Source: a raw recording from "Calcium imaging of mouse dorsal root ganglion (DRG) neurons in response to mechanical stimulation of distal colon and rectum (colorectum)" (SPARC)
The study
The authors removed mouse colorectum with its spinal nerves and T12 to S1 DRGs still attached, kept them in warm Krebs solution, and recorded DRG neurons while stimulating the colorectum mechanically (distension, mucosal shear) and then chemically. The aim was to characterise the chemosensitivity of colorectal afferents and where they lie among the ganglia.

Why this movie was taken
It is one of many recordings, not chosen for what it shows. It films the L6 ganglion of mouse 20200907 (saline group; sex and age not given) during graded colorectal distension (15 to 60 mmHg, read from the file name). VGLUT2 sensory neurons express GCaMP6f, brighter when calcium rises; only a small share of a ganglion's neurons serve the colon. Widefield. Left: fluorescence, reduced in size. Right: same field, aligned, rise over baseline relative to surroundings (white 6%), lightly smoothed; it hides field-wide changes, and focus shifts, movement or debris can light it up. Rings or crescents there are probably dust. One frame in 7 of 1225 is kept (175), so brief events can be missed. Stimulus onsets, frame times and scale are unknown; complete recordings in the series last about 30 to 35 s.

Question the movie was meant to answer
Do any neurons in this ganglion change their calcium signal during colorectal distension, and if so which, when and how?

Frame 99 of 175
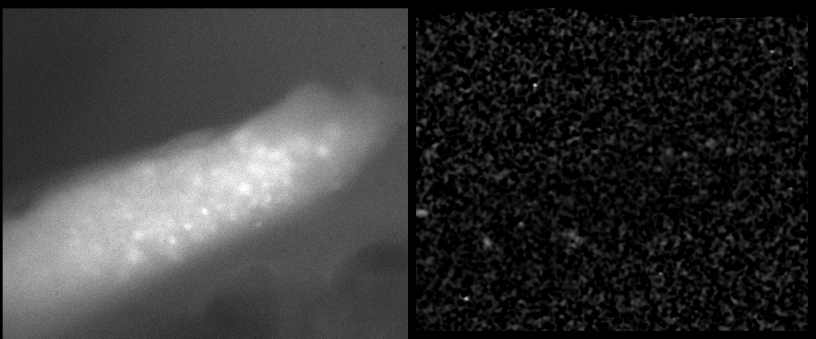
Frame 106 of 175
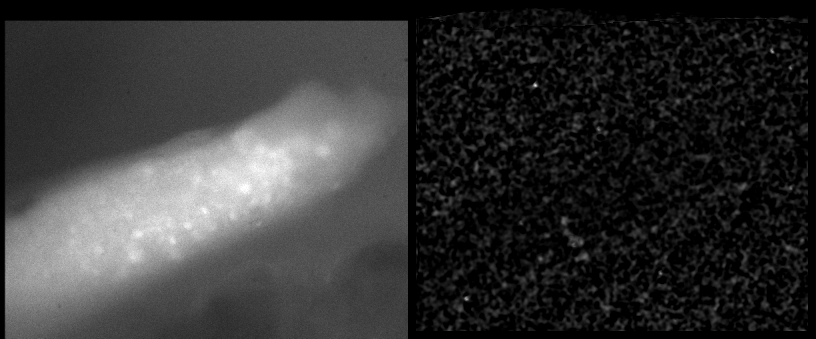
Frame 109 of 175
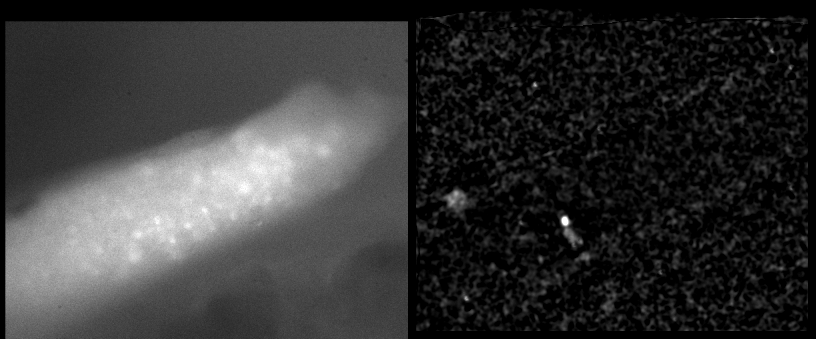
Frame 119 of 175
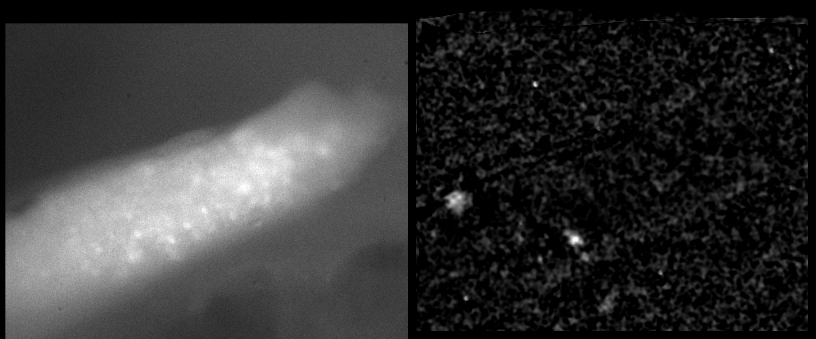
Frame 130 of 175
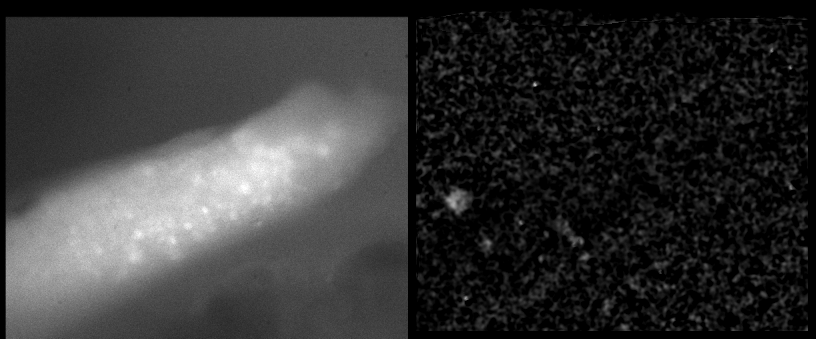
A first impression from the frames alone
One neuron may be most active around release of the two highest pressures (OFF-type response). The notes treat the faint patch at frames 87-100 and the faint spot at 128-150 as two cells. In the close-ups they lie at the same place, so they are probably one soma. It is clearest at frames 99-100, just after the ganglion slides back at 97-98. It reappears near the slide at 130, is strongest around 136-140, fades by about 145 and returns weakly near 150. At the frames shown after the first two releases (34-40, 65-70) no distinct spot is visible. Seen: shared position and timing. Inference: a cell driven by gut recoil, contraction after emptying, or after-discharge following strong distension. Against a clean OFF response, it starts weakly before the third release, faint traces occur at 110 and 125, and it is lost quickly after 100. A nearby sharp speck, probably not a cell, is also visible at 99, 100 and 130, so focus matters, but that speck is absent or indistinct at 140 when the soma is strongest.

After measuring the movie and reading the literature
A gut neuron brightest after strong stretch ends
In a mouse spinal sensory ganglion, one cell out of 30 active spots was quiet during two gentle gut stretches and brightest just after two strong ones ended, but that is only two events, and a second recording suggests a slow responder to strong stretch that keeps firing rather than a true 'release' detector.

Tests first. The decisive ones, pressure or contraction recording and repeated releases of a single strong step, cannot be run here. A field-wide test of locking to both releases came out against the strong claim: another pixel ties with this cell and 17% of time shifts give as large a value somewhere.

The question is whether one L6 neuron fires on release of the two strongest colorectal distensions. The ganglion moves with each distension, and the alignment border records four graded steps at about 7-31, 41-64, 73-97 and 106-129, fitting the published 15-60 mmHg protocol.

The observation holds. The patches at 87-100 and 128-150 are one soma at (79,242), visible in raw fluorescence. It is flat in steps 1-2 and after their releases, rises slightly late in step 3, jumps at 98-101, returns at 102-105, is modestly raised in step 4, jumps at 131, peaks near 139, has another bump at 148-151 and ends by about 155. By post-release level it ranks first in the ganglion for both releases, 1 of 30 active spots. Offset does not explain it at matched values. Local sharpness did rise with step 4, but it is equal when the cell is bright (134-141) and dark (155-175).

The OFF reading is only partly supported: 2 of 4 releases, one recording, windows picked after looking, activity before both releases. In Lyr2 a spot 2 px from the predicted place climbs throughout 60 mmHg, peaks just after release and vanishes within about a second; Lyr1 shows no clean copy. If the Lyr2 spot is the same cell, a late-recruited high-threshold response with a variable tail fits best (about 55%); a true OFF or recoil-driven cell is about 17%.

A by-product may be worth more. One bright neuron matched across Lyr1 and Lyr2 responds in steps 2 and 3, is low throughout step 4 and is bright again after that release, in 2 of 2 recordings. In the Lyr3 movie 0 of 10 strong step-3 spots behave so. Silencing by strong distension is one explanation; slack wall or focus are untested. It is one cell in one mouse.

The nearest paper, PMC6513768, and the source paper sort cells by pressure and shear; the parts I read describe no post-release class. Figures were not available and the literature search was keyword-limited. Muscular afferents answer contraction, so firing after emptying would not be surprising. The full-rate file and single 60 mmHg steps with slow and fast release under pressure recording would decide.

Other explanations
1) True OFF / recoil- or contraction-driven afferent, about 17%. For: steps up at releases 3 and 4. Against: pre-release activity, no response at releases 1-2, a second bump at 148-151 with no tissue shift, mainly an ON ramp in Lyr2. Two events only.
2) Slow spontaneous activity coinciding with releases, about 15%. For: two events, the late bump, 17% field-wide null. Against: 0 of 156 shifts of its own trace match.
3) Silencing at 60 mmHg with recovery, about 6%. For: such a pattern is seen in one other cell (below). Against: the candidate has no step-2 or early step-3 response.
By-product cell: (79,201) in Lyr1 = (59,214) in Lyr2 responds in steps 2-3 (+2.6/+7.6%; +3.4/+5.0%), is low in step 4 (-0.6, -1.0%) and bright again at 134-141 (+4.6, +1.5%). Of strong step-3 spots, those below 25% in step 4 number 0 of 10 (Lyr3), 2 of 16 (Lyr2), 1 of 10 (Lyr1): one cell repeats, in one mouse. Block, slack gut wall or local focus are untested.
4) Focus, motion or dust, about 7%. For: tissue moves at each release; local sharpness around the cell rises from 106 at baseline to 173 in step 4 and stays about 165, so focus did change although the wider index was flat. Against: sharpness is the same at 134-141 (165) and at 155-175 (165), when the cell is bright and dark; matched-offset comparison; blob fixed in tissue coordinates.

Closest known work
Nearest: PMC6513768 (opened in parts): same preparation type, 791 afferents, 15-60 mmHg 5-s steps, HT-muscular 18.2% of L6, GCaMP6f back to baseline in 1-2 s. Same: a high-threshold L6 colorectal afferent. Differs: no off or after-discharge class in the passages read. Left as new: only one cell with larger signal after than during 60 mmHg.
PMC7991386 (opened): same protocol and classes; no release response in the parts read. PMC6288476 (opened by keyword): review; muscular afferents also answer contraction, which would permit a recoil response. PMC3791392 (opened by keyword): no match for stretch release. PMC13254814 (opened by keyword): bladder afferents; no release response in the passages returned.

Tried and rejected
Offset as sole cause (R2 0.25; fails at matched offset). Fixed-sensor dust (speck follows offset, candidate does not). Two separate cells (one centroid). Locking at releases 1-2 (null >= observed 0.23). Field-wide release locking: not significant. Layer alignment by activity maps gave a false zero shift; structural NCC used. Trace correlation across layers: Lyr2 0.45-0.50 v null 95th percentile 0.49, Lyr1 0.27-0.37, so it does not prove identity. Lyr2 spot (204,142) meets the post-release criterion for both releases but does not repeat in Lyr1; Lyr1 spots (102,163) and (176,229) pass only an early window. Same window in L5 and T12 gives chance maxima of 1.0% and 5.0%; the T12 value exceeds the candidate, in a noisier movie of unknown timing. Not runnable: all 1225 frames, single 60 mmHg steps, slow/fast release, pressure or contraction record.
Processing: one frame in 7 is kept, so bursts may be missed and rise times blurred to about 0.2 s. The right panel is smoothed and baseline-relative, but the signal is in the left panel with no such filter, whose frames are independent (lag-1 correlation 0.01) and in unfiltered soma averages, so display did not create it.

